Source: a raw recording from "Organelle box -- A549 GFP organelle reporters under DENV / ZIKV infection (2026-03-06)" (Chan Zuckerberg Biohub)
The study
Live human A549 lung adenocarcinoma cells, each well carrying one GFP-tagged organelle marker, are imaged in 3D every 6 h on a spinning-disk confocal, in two uninfected wells, one Dengue-infected and one Zika-infected well per marker. The archive gives no dose and says only that filming began a few hours after virus was added to the infected wells.

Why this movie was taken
It is one field of uninfected control well B2, from a routine collection and not chosen for what it shows. Left panel: GFP-tagged TOMM70 (mitochondrial outer membrane), a maximum projection that may not span the cells' whole depth, shown at gamma 0.7 with fixed contrast; the brightest parts can saturate. Right panel: label-free phase of the same field, one plane. 0.353 µm per pixel. Only 4 frames, at 0, 6, 12 and 18 h after the first; cells can move, divide or detach unseen between them. There is no nuclear or infection marker, and no correction for bleaching, drift or focus. Fields of one well may overlap and are not independent replicates.

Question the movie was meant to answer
Without virus, how do the mitochondrial signal and the cells' number, shape and arrangement compare across the four time points, as a reference for the infected wells?

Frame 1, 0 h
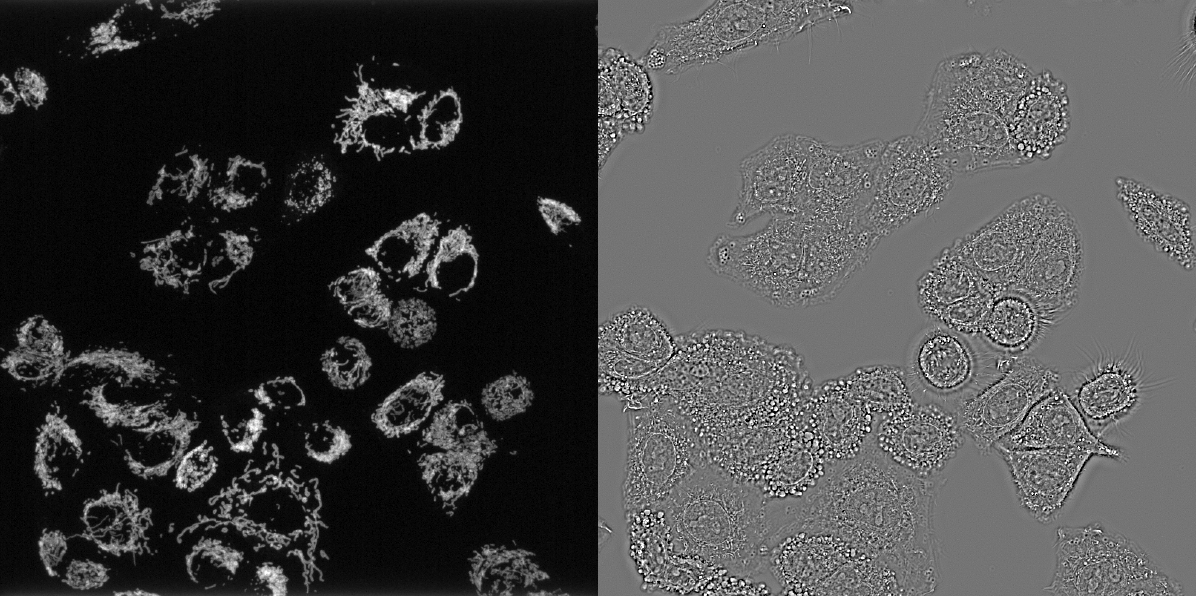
These A549 cells, an epithelial line from a lung adenocarcinoma, carry GFP on TOMM70, an outer-membrane receptor that takes chaperone-bound precursor proteins and passes them to the mitochondrial import pore. The label therefore outlines mitochondria but does not report their membrane potential or respiration. Mitochondria constantly fuse, divide and travel along microtubules, so their form reflects cell shape, cell cycle and stress. TOMM70 also takes part in antiviral signalling through MAVS, but with no virus here, this well shows how much mitochondria and cells vary on their own.

The culture is subconfluent: spread cells form islands covering a little over half the field. Most keep tubular mitochondria packed around an unlabelled nucleus, often denser on one side, while one large, flat cell in the lower island spreads its tubules far apart. One cell in the upper island is flat yet has mostly dot-like mitochondria, so fragmentation occurs without infection. Two round cells, one against the central island and one beside the right-hand group, both have short mitochondria scattered throughout and both trail retraction fibres. Together these suggest mitosis, when mitochondria are normally fragmented (PMC8595210), though no chromosomes are labelled and fibres also form when interphase cells round up (PMC10165398). A third round cell keeps long tubules around a dark centre, so rounding alone does not define one state. Many cells are packed with refractile granules, possibly lipid droplets or lamellar body-like vesicles.

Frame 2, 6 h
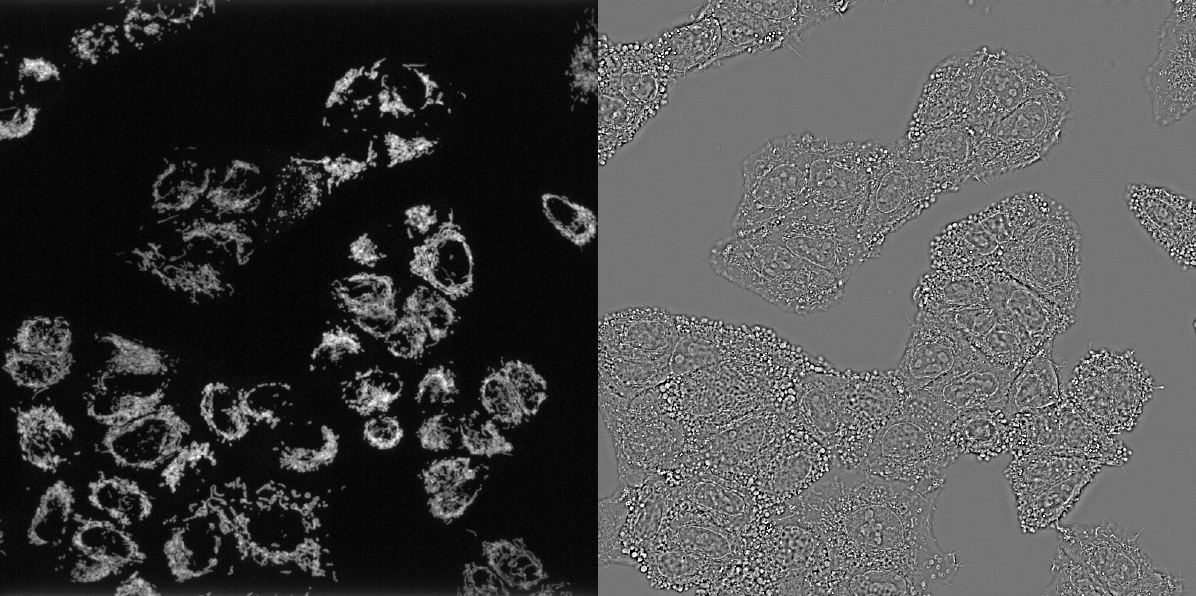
The uninfected culture is growing and closing ranks: free-standing cells have spread and joined their neighbours, so the central island now connects to the lower and right-hand groups. Such joining reflects lamellipodial spreading and new cell-cell contacts, and division probably adds cells. Where the suspected mitotic cell on the central island sat, two small adjacent cells now hold tubular mitochondria, as expected if daughters re-fuse their networks after mitosis. The second round cell with retraction fibres has likewise given way to a flattened, granular pair with two mitochondrial masses side by side, so it too probably divided. A flat cell of the central island now shows two close-set nuclei with a compact mitochondrial clump on either side, which suggests a third division or a binucleate cell. The two or three cells at the far end of the dot-like cell's island are now about four, and a new flat cell has spread in across the field border, so migration also adds cells.

The cell with dot-like mitochondria is still flat and fragmented, so its state is lasting rather than mitotic; fusion there may be impaired, or fission high. The large flat cell also keeps its dispersed tubules. TOMM70 signal shows no obvious overall rise or loss, and no clear cell death is visible.

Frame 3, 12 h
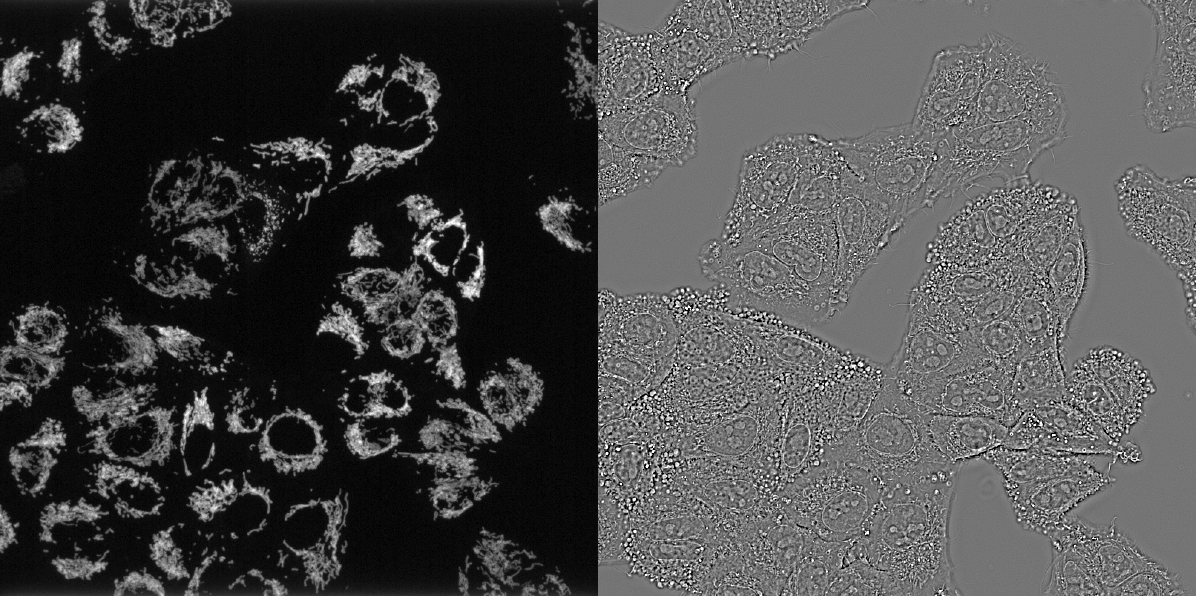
The uninfected culture keeps filling in, and two islands dock: the cells at the far end of the dot-like cell's island reach the central island through thin lamellae and fibres, while the island's opposite flank spreads a flat lamella against the granular edge of the lower sheet, closing a gap of roughly 10 µm. A pocket of bare substrate is now enclosed between them. Cell spreading and probably division drive this. At the central island's right edge, one large cell with a mitochondrial ring has become two narrower, brighter neighbours, each with its own nucleus. They may be daughters; their combined signal is close to that of the single cell, so their brightness probably reflects denser packing rather than more TOMM70. The small round cell between the central and right groups has given way to flatter, elongated cells with taut borders, suggesting pulling across contacts.

Mitochondria follow these shape changes. Near the lower sheet's edge, a one-sided crescent has probably become a complete perinuclear ring, while a narrow cell aligns its tubules lengthwise. The large flat cell's dispersed network is no longer recognisable: crowding, division or movement could explain that, so the pattern was not permanent. The dot-like cell, now squeezed between neighbours, remains fragmented. No clear death or culture-wide fragmentation appears.

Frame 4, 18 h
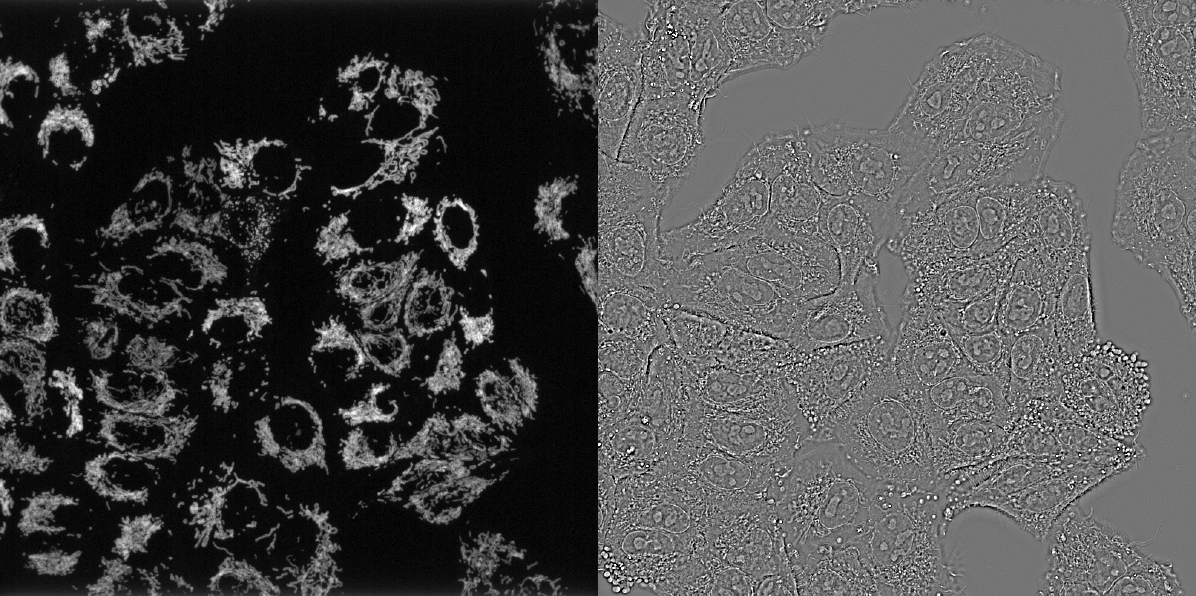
Most of the uninfected culture is now one sheet covering about four-fifths of the field: the dot-like cell's island has broadened its contact with the lower sheet, reducing the pocket of bare substrate beside the central group to a narrow slit. A group at the field's border, separate until now, has also joined both that island and the lower sheet. The bay at the lower right is shrinking under a taut, arched border, probably drawn by contractile actin and lamellipodial crawling. The formerly isolated cell at the far right has given way to flatter cells that touch those above. Division may still add cells, but no mitosis is evident here.

Mitochondria keep rearranging as cells change shape. The ringed cell in the lower sheet now has an opening in its ring, so perinuclear rings are probably transient. At the central group's right edge, one cell has gained a closed ring, while its narrow neighbour probably gathers mitochondria at one end. A flat cell low in the sheet now shows sparse, long tubules, though whether it is the earlier flat cell cannot be told.

The dot-like cell has stayed fragmented throughout, without spread to its neighbours. No clear death, culture-wide fragmentation or overall TOMM70 change appears over 18 h, giving a reference in which single-cell fragmentation alone would not indicate infection.

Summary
Uninfected A549 cells spread, attach to neighbours and probably divide until islands merge into a sheet, and their mitochondria are continually reshaped to fit. At 0 h separate islands and several rounded cells shared open substrate. By 6 h rounded cells had given way to flatter ones, and the sites of two suspected mitoses each held two mitochondrial masses, consistent with daughters rebuilding tubular networks. The central island had joined the lower and right-hand groups. By 12 h the dot-like cell's island touched both the central island and the lower sheet, and by 18 h a further group at the border had joined them, although open areas remained above and to the right.

TOMM70-labelled mitochondria stayed mainly tubular and perinuclear, shifting among crescents, rings and lengthwise bundles, probably through microtubule transport, fusion and fission as cells changed shape. One flat cell, apparently the same throughout, kept dot-like mitochondria. No division was caught directly, and no clear death was seen.

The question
The movie answers this partly. Cells covered about 57, 63, 72 and 81% of the field at 0, 6, 12 and 18 h, and islands merged in every interval. Nuclei recognisable in phase rose from roughly 40 to roughly 65, a count by eye. Area per cell therefore did not clearly grow; the rounded cells flattened, but the culture filled mainly by gaining cells. Division probably contributes, but migration across field borders also changes the number. TOMM70 signal within labelled mitochondria stayed within about 5% over the four frames, with no culture-wide fragmentation, while individual cells varied widely in layout and brightness. Rounding at 0 h and lasting fragmentation in one cell therefore occur without virus. Four frames from one field cannot give division, death or fragmentation rates, and projected brightness depends on cell thickness and bleaching as well as TOMM70 amount.

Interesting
1. One cell appears to keep fragmented mitochondria from 0 to 18 h while its neighbours stay tubular. It may have impaired fusion, excess fission or damaged mitochondria. Persistence is fairly likely, the cause unknown. Frequent imaging with a potential dye, then staining for OPA1, mitofusins and DRP1, would test this.

2. Cells in the island around it are dimmer in TOMM70 than those in the central group at all four times, by about 20 to 40%, while cells attached at the island's far end are bright. The dim cells may be a clone with low tagged expression, or may be flatter. Confidence is moderate to high for the difference, low for its cause. Volume-integrated GFP, total TOMM70 staining and lineage tracking would separate these.

3. Refractile granules vary strongly between cells. Rows of them line some free edges at 6 and 12 h, but bright spots are not consistently denser at edges than inside islands; they become sparser in both places between 6 and 18 h. Lipid or lamellar stores might fall with crowding, or flattening or a change of focus might make them less visible. Confidence is low to moderate. Lipid-droplet and lamellar-body markers in 3D at controlled densities would help.

